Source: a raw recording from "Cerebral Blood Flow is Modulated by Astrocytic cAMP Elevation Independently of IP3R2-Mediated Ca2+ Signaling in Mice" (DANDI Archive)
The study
The authors ask whether a rise in cAMP in mouse cortical astrocytes changes blood vessel diameter, and whether this needs calcium release through the IP3 receptor type 2. Other recordings use a light-activated cyclase (bPAC), IP3R2 knockouts or whisker stimulation.

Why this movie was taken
It is one of several startle sessions, a comparison without bPAC light stimulation. An awake female Mlc1-Pink Flamindo mouse, 17 weeks, is filmed from above with a one-photon macroscope; the view spans both hemispheres. Astrocytic Pink Flamindo brightens as cAMP rises; vessels are dark and single cells are not resolved. Left: fluorescence, fixed contrast. Right: smoothed change from the first 16 s (mid-grey none, white brighter, black dimmer; full range ±4.3%). The clip covers 0 to 119.2 s in 150 frames, about 0.8 s apart, each averaging 4 raw frames; it is an excerpt (raw frames 601-1200 of 7440). Startle times are not stored; one probably falls near 24 s, inferred from other recordings. Small sideways shifts were corrected, bleaching was not. Blood volume, movement and bleaching also change brightness, including along the large venous sinuses. Scale not recorded; the picture may be rotated or mirrored. The recording was not chosen for its content and may be uneventful.

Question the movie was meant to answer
Does the astrocytic cAMP signal over the cortex change during a startle session, and if so when, where and in which direction?

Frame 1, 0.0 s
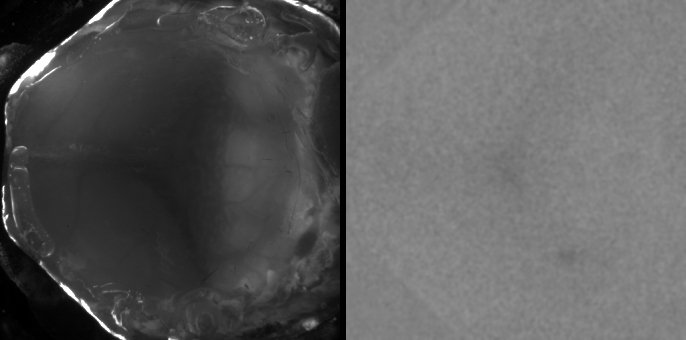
The movie follows the astrocyte network of an awake mouse's dorsal cortex, in which Pink Flamindo reports cytosolic cAMP as the pooled signal of many cells. Astrocytes tile the cortex and wrap its vessels with endfeet, so they can sense neuromodulators and act on blood flow. In other work, startle drives noradrenaline release, and astrocytic α1 receptors then trigger fast IP3R2-dependent calcium release. β receptors couple through Gs to adenylyl cyclase and raise cAMP more slowly, over tens of seconds, but only when noradrenaline release is prolonged: unpredictable air puffs over 10 s raised calcium in auditory cortex astrocytes without a detectable change in Pink Flamindo (PMC6981284). A small response or none is therefore a realistic outcome here. This session asks whether the animal's own arousal moves cAMP without bPAC light, and whether any change is cortex-wide or local.

The astrocytes now appear to be at rest. The change map is almost uniformly neutral, though this frame belongs to its own reference period, so it shows steadiness rather than absolute cAMP. Blood absorbs light along the dark tracts, probably including the midline sinus, and the tissue fluorescence is uneven, which may reflect expression, illumination or the window as much as cAMP. Two faint dim patches, one near the centre and a smaller one toward the cortical margin, are more likely small fluctuations in blood volume or movement than local falls in cAMP.

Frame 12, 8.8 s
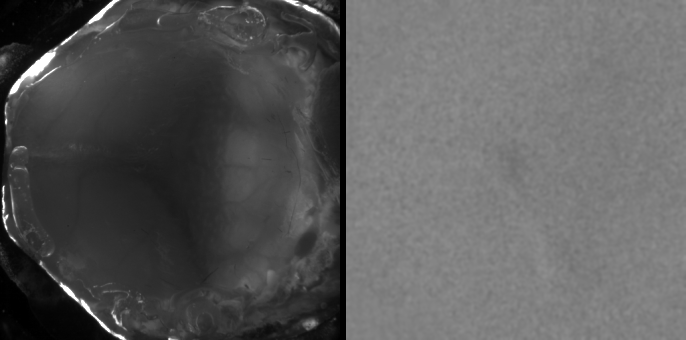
The astrocytes are still at rest: over these nine seconds their pooled cAMP signal neither climbs nor falls in a sustained way, and most of the cortex stays within about 0.2% of neutral. The flicker sits mainly at the vessels. The weak central dimming, up to about 0.5% near 3 s, vanishes for single steps at 0.8, 6.4 and 8.0 s and returns each time, close to where the dark midline tract meets the curved one, probably a confluence of the large venous sinuses. The smaller patch toward the margin rises and falls with it, and a faint pale streak now runs along the curved tract.

Swings that reverse within a second or two and follow large veins fit changing blood volume or slight brain movement better than cAMP, which usually builds and decays more slowly through cyclase and phosphodiesterase activity. The two patches flickering together strengthens the earlier reading. All of this lies within the reference period, so it mainly shows the size of vascular fluctuation that any startle response must exceed.

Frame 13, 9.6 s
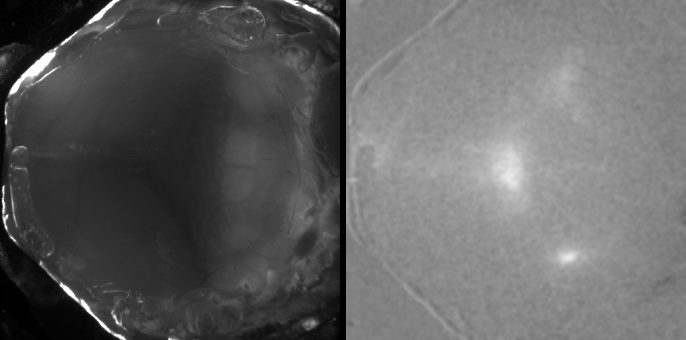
The large venous sinuses have probably lost blood abruptly as the mouse moved or strained, uncovering fluorescence that the blood normally absorbs. Within one 0.8 s step, the presumed sinus confluence and the small spot toward the margin, both of which had been flickering dim, turn strongly bright, by roughly 3 to 4%. A weaker patch appears in the opposite hemisphere, along with a pale streak along the midline tract. The window rim shows paired light and dark edges at the same moment, so the head or brain shifted too, and displacement or defocus may contribute.

The rest of the cortex is only slightly paler. Such a fast, vein-centred jump is unlikely to be astrocytic cAMP, and it comes well before the probable startle time, so a spontaneous movement is a better guess. The earlier flicker therefore underestimated how large non-cAMP swings can be; whether this one reverses within seconds will test the reading.

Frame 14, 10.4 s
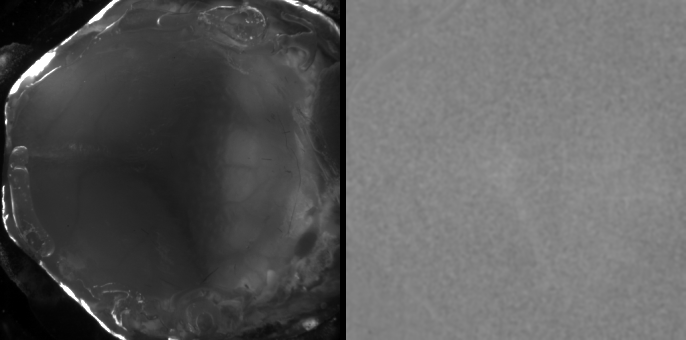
The sinus region has returned almost to its resting state within one 0.8 s step, so the jump was a brief mechanical or vascular transient and not a cAMP response. The bright patches at the presumed confluence, at the marginal spot and in the opposite hemisphere have gone, leaving only a trace of pallor at the confluence and along the curved tract. Astrocytes would have to degrade cAMP through phosphodiesterases, and the sensor release it, before Pink Flamindo dimmed, which normally takes many seconds.

The paired edges at the window rim have largely faded at the same moment, so the head or brain probably shifted and settled back. My earlier preference for blood loss from the sinuses was too firm: displacement or defocus fits at least as well, and both may have contributed.

The wider cortex is again near neutral. If the movement came with arousal and noradrenaline release, any cAMP rise could still follow over the next seconds, but none is visible yet.

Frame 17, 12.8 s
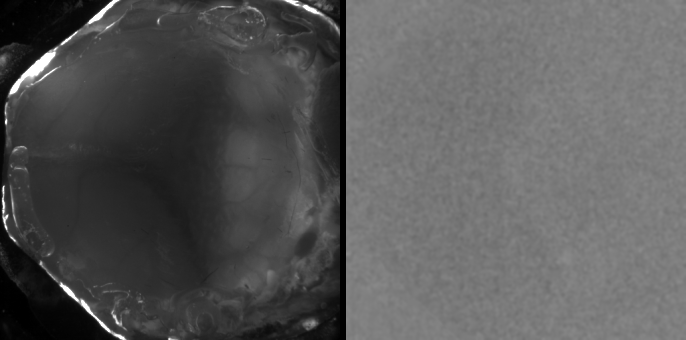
The astrocytes show no cAMP rise in the three seconds after the movement; if anything, the cortex dims very slightly. The trace of pallor at the presumed sinus confluence and along the curved tract is gone by about 11 s, so the sinus region has settled. By 12.8 s a faint, diffuse darkening spreads over cortex on both sides of the midline, away from the brighter tissue near the opposite margin. It amounts to well under 1%, and so far only this last frame shows it clearly.

If it persists, its breadth and its delay of about three seconds would fit a small rise in cortical blood volume. In other awake mice, brief movements dilate arterioles within one to three seconds, and the added haemoglobin absorbs more light. That is a guess here: slight defocus or ordinary flicker could look the same, and a true fall in cAMP cannot be excluded.

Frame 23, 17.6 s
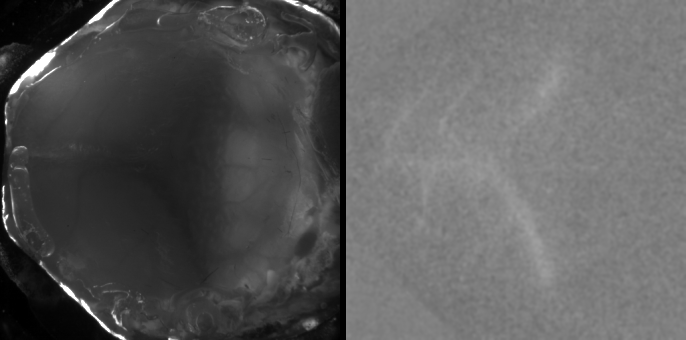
The venous system is now changing more than the astrocyte network: from about 15 s the large draining vessels brighten steadily over some 2 s, and they are still bright at 17.6 s. The signal traces the midline sinus, the curved tract and its mirror partner in the other hemisphere, plus thin tributary veins. This branching pattern supports a sinus confluence, probably with paired transverse sinuses. It builds gradually, without the rim edges seen at 9.6 s, so another shift of the head is unlikely.

Meanwhile the surrounding cortex, which had stayed about 0.3% dim until 14 s, climbs back to neutral as the veins brighten; by 16 to 17 s only its lateral parts are still dim, by 0.1 to 0.2%. Together these fit a delayed blood-flow response to the movement: more blood in the tissue, then better-oxygenated blood in the veins, which absorbs less of the sensor's emission. That is a guess; shrinking venous volume would look similar. A vessel-bound gain of about 0.5 to 0.7% does not show cAMP rising, and the cortical recovery ends at baseline, so no cortex-wide astrocytic increase is visible.

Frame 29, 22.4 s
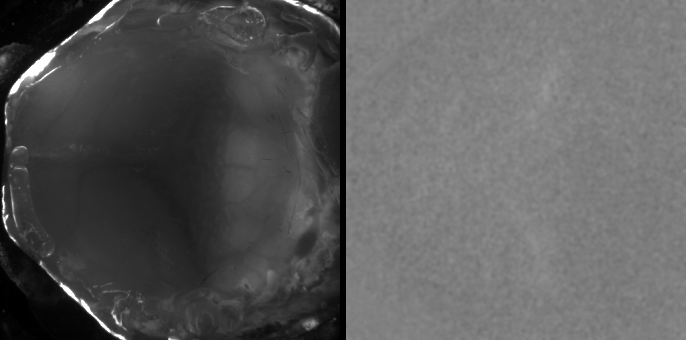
The cerebral veins are returning to rest, and the astrocytes still show no cortex-wide cAMP rise. At 18.4 s the mouse probably moved again: the sinus confluence and the small marginal spot brighten within one step while paired edges reappear at the window rim, a weaker repeat of 9.6 s. The marginal spot has halved by 19.2 s and is gone by 20 s, and the confluence drops back by 20 s, leaving the curved tract and its partner, which then decline more slowly until only traces remain at 22.4 s.

So two processes overlap: a brief movement transient, and a venous change lasting about 7 s. The cortex had already lost its faint darkening while the veins were near their peak, and it now stays within about 0.1% of neutral. Tissue and veins therefore recovered at different times, as expected if tissue blood volume settles before the draining veins do, although narrower veins or less venous volume remain possible and repeated small movements could have prolonged the response. A darkening that lifts within a few seconds is also unlikely to be a sustained fall in cAMP. The network is near neutral just before the probable startle.

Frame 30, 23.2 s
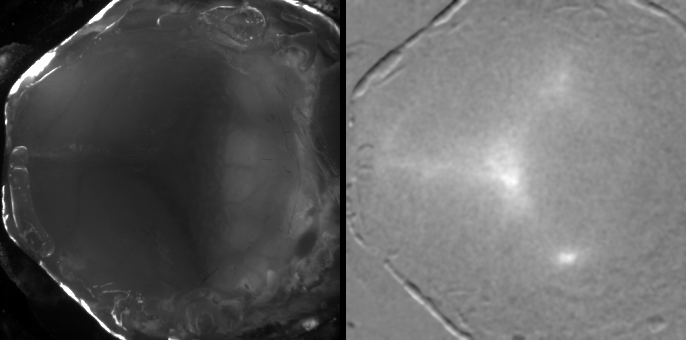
The mouse has probably moved abruptly again, this time close enough to the estimated 24 s to be the startle reflex itself. Four other mice of this series also jolt at 23 to 24 s, which favours the stimulus. In other work, brainstem circuits drive that reflex within tens of milliseconds, so one 0.8 s step could contain the whole jerk. The sinus confluence and the small marginal spot brighten strongly in this step, with weaker brightening along the midline sinus and in the opposite hemisphere, while paired edges reappear along the window rim. This repeats the pattern of 9.6 s, so displacement, defocus and blood shifting within the sinuses explain it better than cAMP. Because similar jolts occurred earlier without a presumed stimulus, another spontaneous movement cannot be fully excluded.

The remaining cortex brightens by about 0.6% in the same step, in both hemispheres and less toward the lateral edge, and the tissue behind the confluence does the same. The dark area beyond the rim is unchanged, but it carries almost no fluorescence and so is no control for movement or blood. A step this fast is not evidence of astrocytic cAMP. If noradrenaline has been released, a cAMP rise should outlast both the jolt and the roughly 7 s venous change, and spread through tissue between the vessels.

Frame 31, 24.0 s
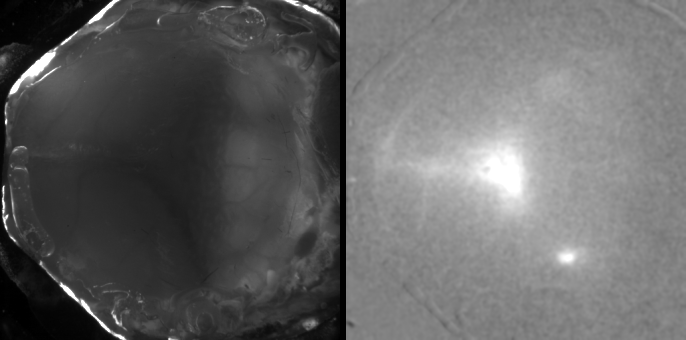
The sinus confluence is probably being emptied or pressed on by the brain, and the event has now outlasted the jolt. Its brightening grows and broadens until it saturates the ±4.3% scale, and the small marginal spot stays bright, while the paired edges at the window rim nearly vanish. At 9.6 s the rim and sinus signals faded together within one step; here they separate, so a shift of the whole head cannot explain this phase. The patch in the opposite hemisphere fades as the confluence grows, which also argues against one uniform displacement.

In other awake mice, most dural vessels constrict during locomotion (PMC4181491), and haemoglobin falls early in the large veins draining to the sagittal sinus and in meningeal veins, before it rises in cortical vessels (PMC11931294). A startled, braced animal could lose blood from the sinus in the same way. That is a guess; the brain shifting or defocusing beneath a still window remains possible.

Astrocytic cAMP is an unlikely cause of so fast and vein-centred a gain. The cortex between vessels is 0.7 to 0.9% paler, little more than in the previous step, and the gain falls to about 0.3% toward the lateral edge, so it probably belongs to the same movement or blood loss.

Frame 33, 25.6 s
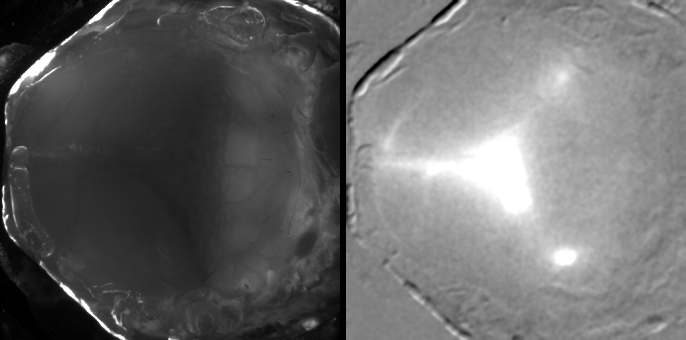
The mouse is probably still moving or bracing, and the disturbance now involves the whole sinus junction. The confluence stays saturated at 24.8 s as paired edges return along the window rim. By 25.6 s those edges are stronger, and the bright area has spread along the midline sinus and into the start of both curved tracts. The patch in the opposite hemisphere returns as a small spot, roughly mirroring the marginal one. It reappears with the rim edges, so its earlier fading was weaker evidence against whole-head displacement than I suggested.

This symmetrical, three-armed pattern fits pressure emptying the connected sinuses, with movement or defocus adding to it; that remains a guess.

The cortex between vessels, already 0.6 to 0.8% paler since the jolt, now reaches about 1%, and the tissue behind the confluence brightens as much. The gain is largest near the midline sinus, about 1.7%, and only about 0.4% near the lateral edge. Because it began in the same step as the jolt and grows with the sinuses, light scattered from them, less tissue blood or movement explains it better than a cAMP rise. Only persistence after the sinuses recover would favour astrocytes.

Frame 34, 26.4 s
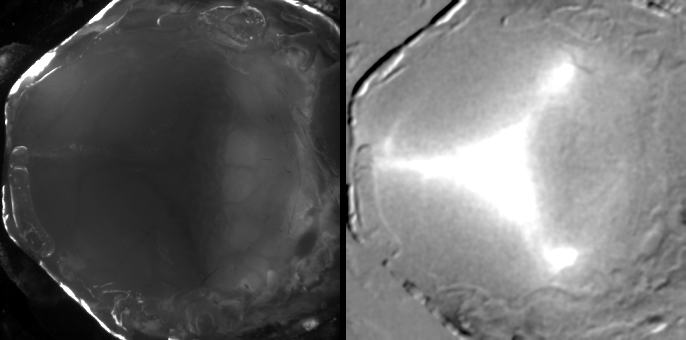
The sinus disturbance is still growing about 3 s after the jolt. The connected venous sinuses are probably being emptied or squeezed as one system, perhaps because the animal is still bracing. Within this 0.8 s step, the saturated region lengthens along the midline sinus and both curved tracts. The marginal spot and its mirror partner also intensify and nearly join the arms, so they are probably stretches of the transverse sinuses and not separate cortical foci. Rim edges strengthen too, so movement or defocus is probably adding to the signal, and clipping hides the true size of the gain.

The astrocytes still show no separable cAMP rise. Pallor in the cortex is strongest beside the sinuses, nearly 2%, and fades to 0.3 to 0.4% near the lateral edge, as expected from scattered light or local blood loss. The tissue on the far side of the confluence gains about 1.4% as well, so the brightening surrounds the sinuses on both sides and is not a cortical signal alone. That gradient argues against a cortex-wide cAMP increase at this stage, although a slow noradrenergic response could still emerge later.

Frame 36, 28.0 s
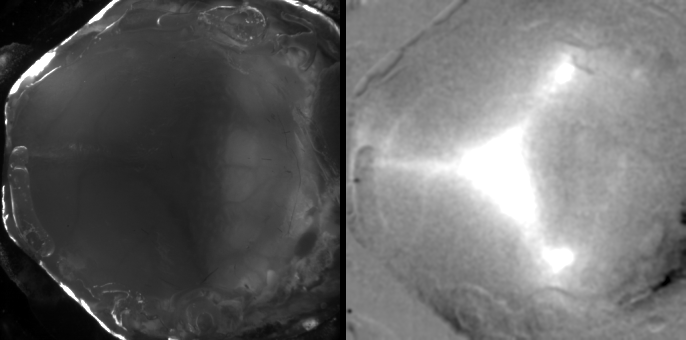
The sinuses are starting to recover as the head settles, but the confluence still has not refilled or returned to its resting position. The rim edges fade sharply by 27.2 s and are faint at 28.0 s. Over the same 1.6 s, the midline sinus shrinks from a broad saturated wedge to a thin pale line, while the confluence and both transverse stretches stay clipped or nearly so. Movement or defocus therefore probably added much of the midline breadth. What remains after the rim quietens is better explained by lasting displacement of blood or brain, perhaps joined by the slower venous response seen from 15 s; clipping hides how much each contributes.

The astrocytes show no separable cAMP rise about 5 s after the jolt. The cortex between vessels has fallen back by about a third but is still some 0.5 to 0.9% paler, with only 0.1% left near the lateral edge and a darker rim beyond that, and the tissue behind the confluence keeps about 1.1%. Pallor retreats with the sinus signal, so it probably shares its mechanical or vascular cause. Rising tissue blood volume could mask a small increase.

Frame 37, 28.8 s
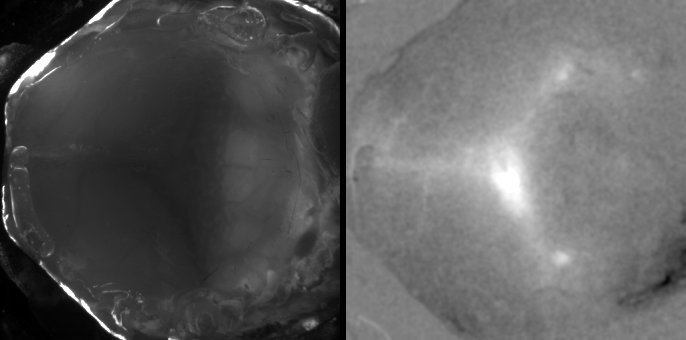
The sinuses are refilling or settling back quickly: within one 0.8 s step the broad saturated triangle at the confluence shrinks to a small core extending into one transverse sinus. Both transverse spots drop out of saturation, and the rim edges are almost gone. A collapse this fast is mechanical in character, so the slower venous response I suggested at 28.0 s can explain little of what was clipped then. It may account for some of what is left, a weak pallor along all three arms and faint streaks that resemble tributary veins, as at 17.6 s.

The astrocytes still show no cAMP rise about 5.6 s after the jolt. With the sinus glare reduced, the cortex drops within the same step to about its starting level: slightly pale beside the sinuses, neutral midway and 0.2 to 0.3% dim laterally. The tissue behind the confluence falls as abruptly, from about 1.1% to 0.1%. The pallor of the preceding seconds therefore did not outlast the sinus event and fails the persistence test. As after the first movement, more blood in dilated tissue vessels is a plausible guess for the lateral dimming, and it could hide a small cAMP increase.

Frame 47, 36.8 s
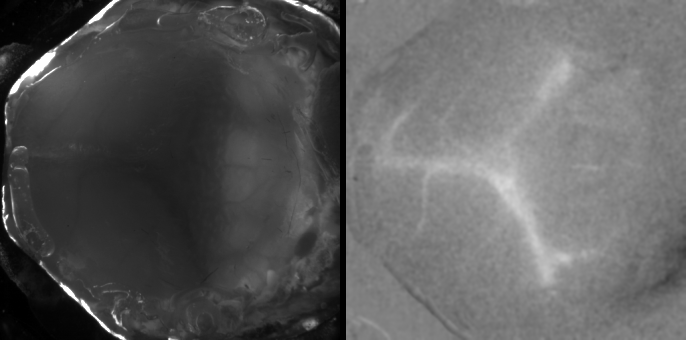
The veins now dominate as a slower blood-flow response replaces the mechanical disturbance. By 30.4 s the blurred patch at the confluence has narrowed into a sharp venous tree, with the midline sinus, both transverse arms and thin tributary veins all brightened. The tree is strongest at about 31 to 33 s, then fades gradually to 36.8 s without fully recovering. This supports the 28.8 s reading that a slower venous component was emerging beneath the jolt.

The peak comes about 8 to 9 s after the jolt, similar to the lag after the 9.6 s movement, but the response is stronger and lasts longer. Better-oxygenated blood draining from dilated tissue vessels fits this course, although narrower veins or reduced venous volume remain possible.

The tissue does not follow the veins. Behind the sinuses it dips to about 0.25% below baseline at 29.6 s, recovers by 31 s, and edges up to 0.3% by 36.8 s as the veins fade. Cortex midway between the vessels swells to 0.3 to 0.4% with the veins and falls back, while its lateral parts stay near or just below baseline. More tissue blood, then its clearance, would explain the dip; no separate cortex-wide cAMP rise is visible some 13 s after the jolt.

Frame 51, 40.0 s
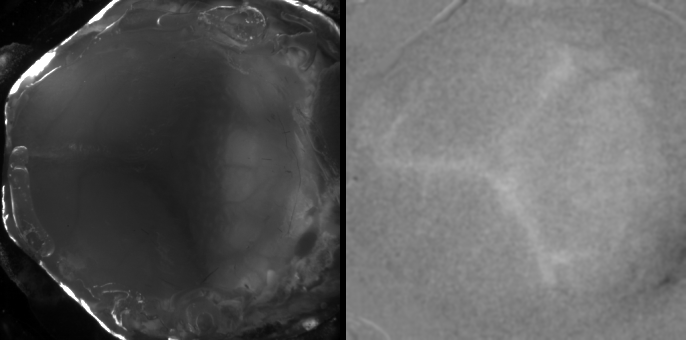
The cerebral veins are returning to rest while the tissue begins a slower gain. The midline sinus and both transverse arms fade steadily over these 3 s, and the thin tributaries are almost lost by 40.0 s, which fits a blood-flow response winding down as vessels regain tone, though narrower veins remain possible. A small change in the rim edges at 40.0 s suggests the head shifted slightly, without a sinus jolt.

The tissue behind the transverse sinuses, probably cerebellum, climbs steadily from about 0.3% to 0.75%. The darker strip between the arms, just beyond the confluence, does not climb with it and stays near 0.8%, so the change belongs to the brighter tissue farther back. It spreads between vessels while they fade, about 17 s after the jolt, so a slow glial cAMP rise is possible, but falling tissue blood volume or the shift could produce it. Cortex is 0.2 to 0.3% above baseline and, for the first time since the jolt, evenly so from near the midline to its lateral edge. That is no larger than earlier swings and could equally be clearing blood. Persistence after the veins settle would strengthen the cAMP reading in either place.

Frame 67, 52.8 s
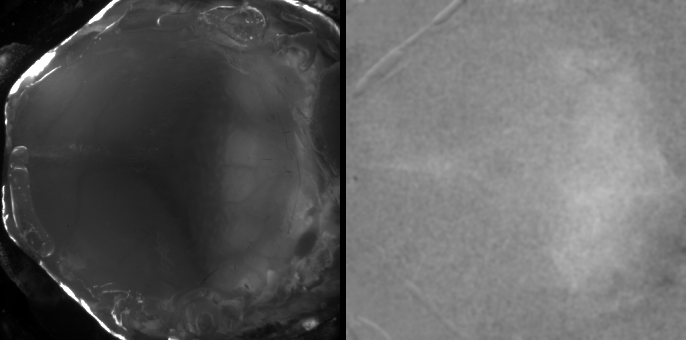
The tissue behind the transverse sinuses is now changing on its own slow course. Its pallor reaches about 1% near 42 s, dips slightly near 46 s, then strengthens to 1.2 to 1.4% by 48.8 to 52.8 s, after both transverse arms have faded. It therefore passes the persistence test set at 40.0 s, which makes a slow glial cAMP rise 25 to 30 s after the jolt a serious candidate. The gain is concentrated in the brighter, segmented tissue, probably cerebellum. Bergmann glia there express MLC1 strongly (PMC7862579), and noradrenaline gives them α1-dependent calcium signals when mice are made to run (PMC7710743), so they are a plausible source, though that work did not measure cAMP.

That remains a guess. Tissue blood volume falling below baseline could unmask fluorescence in the same way, and persistent rim edges suggest a small lasting shift or defocus.

Cortex takes part weakly: both hemispheres rise together to 0.3 to 0.4% at 48 to 50 s and ease to 0.2 to 0.3% at 52.8 s, evenly out to the lateral edge. A blurred pallor along the midline sinus waxes and wanes with it, so blood probably contributes to this cortical gain, and a small astrocytic cAMP rise cannot be separated from it.

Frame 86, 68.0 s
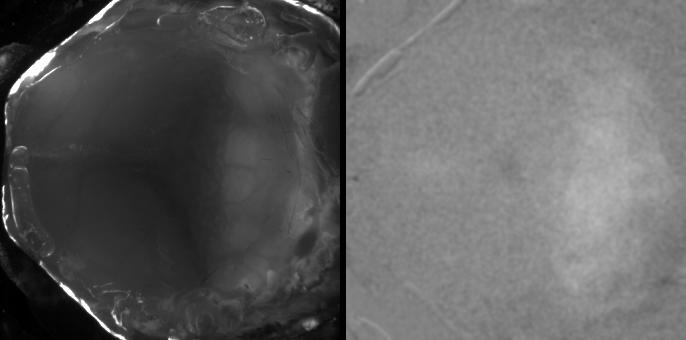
The tissue behind the transverse sinuses, probably cerebellum, is holding its gain instead of continuing to rise. Its pallor peaks near 1.45% at 59 to 62 s and is still about 1.3% at 68 s, about 45 s after the jolt. The rim edges weaken from about 61 to 66 s and sharpen again by 68 s without the pallor following, so the lasting head shift I suggested at 52.8 s explains it less well. A sustained glial cAMP rise, with cyclase activity balancing phosphodiesterases, remains plausible, but so does a prolonged fall in tissue blood volume.

The midline pallor waxes and wanes, then weakens by 68 s, while a small spot at the sinus confluence becomes faintly dimmer than its surroundings from about 58 s and more clearly so by 68 s. Local venous refilling is a likely cause of both.

Cortex keeps a weak gain across both hemispheres, about 0.4% at 58 to 62 s and 0.25 to 0.3% at 64 to 68 s. A slow astrocytic cAMP rise could do this, but its small ripples follow those of the midline sinus, as blood would. Dilution by background is a poor explanation for the difference in size, because the brighter hemisphere is nearly as fluorescent as the tissue behind the sinuses.

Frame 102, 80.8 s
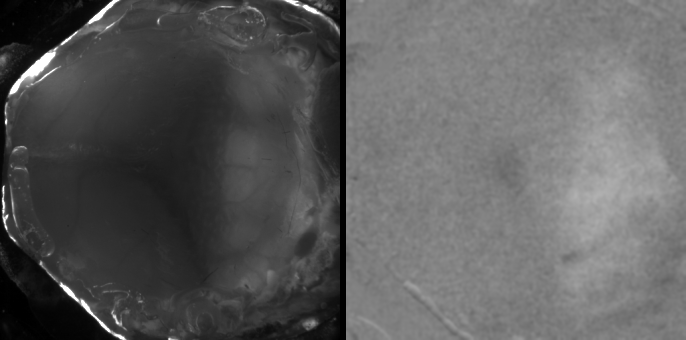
The tissue behind the transverse sinuses, probably cerebellum, keeps most of its gain almost a minute after the jolt: it holds at about 1.2% until 78 s, then slips to 1.0% by 80.8 s and looks patchier. Meanwhile one set of rim edges fades by about 74 s and another emerges along a different stretch of the window, so the head has probably settled in a new position. The pallor does not change with it, which further weakens displacement as its main cause. A sustained glial cAMP rise, now perhaps starting to decline, and reduced tissue blood volume both remain possible.

The sinuses are drifting the other way. The confluence stays dim and broadens by 80.8 s, and the marginal transverse stretch darkens intermittently from 70.4 s, most clearly at the end. These sites brightened during the jolts and flickered dim at rest, so fuller sinuses or a changed brain position is likelier than locally falling cAMP.

Cortex holds its weak gain of about 0.25% until 78 s and loses most of it by 80.8 s, in the same steps as the slip behind the sinuses. A fall shared by cortex, cerebellum and sinuses within about 3 s suggests returning blood more than cAMP being degraded in separate tissues.

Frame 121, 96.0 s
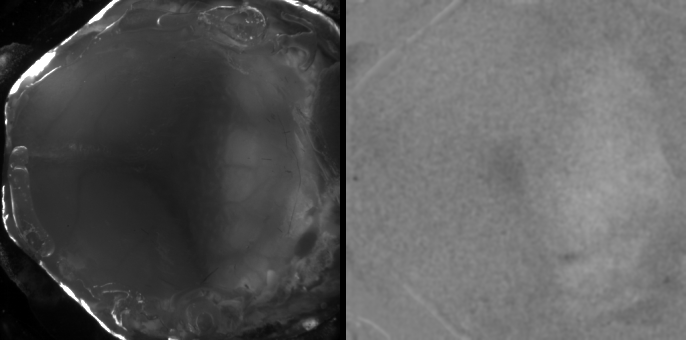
The tissue behind the transverse sinuses, probably cerebellum, is now losing its gain: its pallor falls unevenly over these 15 s to about 0.6%, somewhat under half its peak, about 73 s after the jolt. It sinks to 0.8% by 83 s, recovers to nearly 1% at 86 s and falls again by 88 s, before one set of rim edges weakens and the opposite set emerges by 91.2 s, so another small head shift cannot explain all of it. If glial cAMP had risen, phosphodiesterases overtaking cyclase activity would give such a slow decline, but not the brief recovery.

Blood is a strong rival. The sinus confluence stays dim and looks somewhat broader and darker by 93.6 to 96 s, so refilling of both sinus and tissue vessels could produce the two trends together. Bleaching could add a slow fall everywhere.

Cortex has given up its weak gain of the preceding half minute: both hemispheres are within about 0.2% of baseline and close to it by 91 to 96 s. The tissue behind the sinuses now stands out alone, because its gain was several times larger and has outlasted the cortical one.

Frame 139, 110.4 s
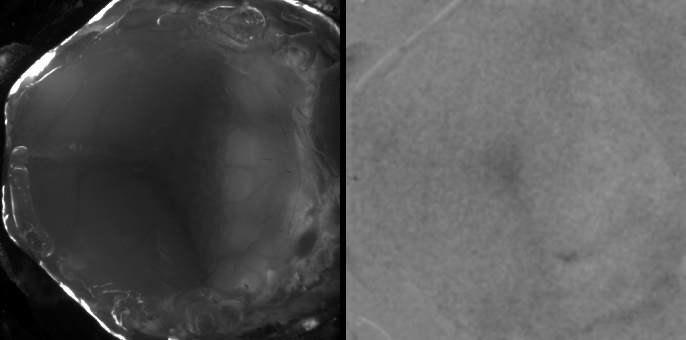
The tissue behind the transverse sinuses, probably cerebellum, is losing the rest of its gain: by 110.4 s, about 87 s after the jolt, only a faint, patchy pallor remains. The decline is uneven. The pallor is firm at 98.4 s, weaker by 103 to 106 s, partly restored at 108.0 s and weak again at 110.4 s. Glial cAMP falling as phosphodiesterases outpace cyclase could explain the slow trend, but these reversals within seconds more likely reflect tissue blood or small movements.

The sinus confluence stays dim, and by 110.4 s its darkening trails into one transverse arm, consistent with a fuller sinus or a lasting positional change. At 108.0 s the confluence is dark while the pallor recovers, so the joint sinus and tissue refilling I proposed at 96.0 s is too simple, although tissue vessels could still refill separately.

Cortical astrocytes show no rise; both hemispheres remain very slightly dark, which bleaching or blood could explain.

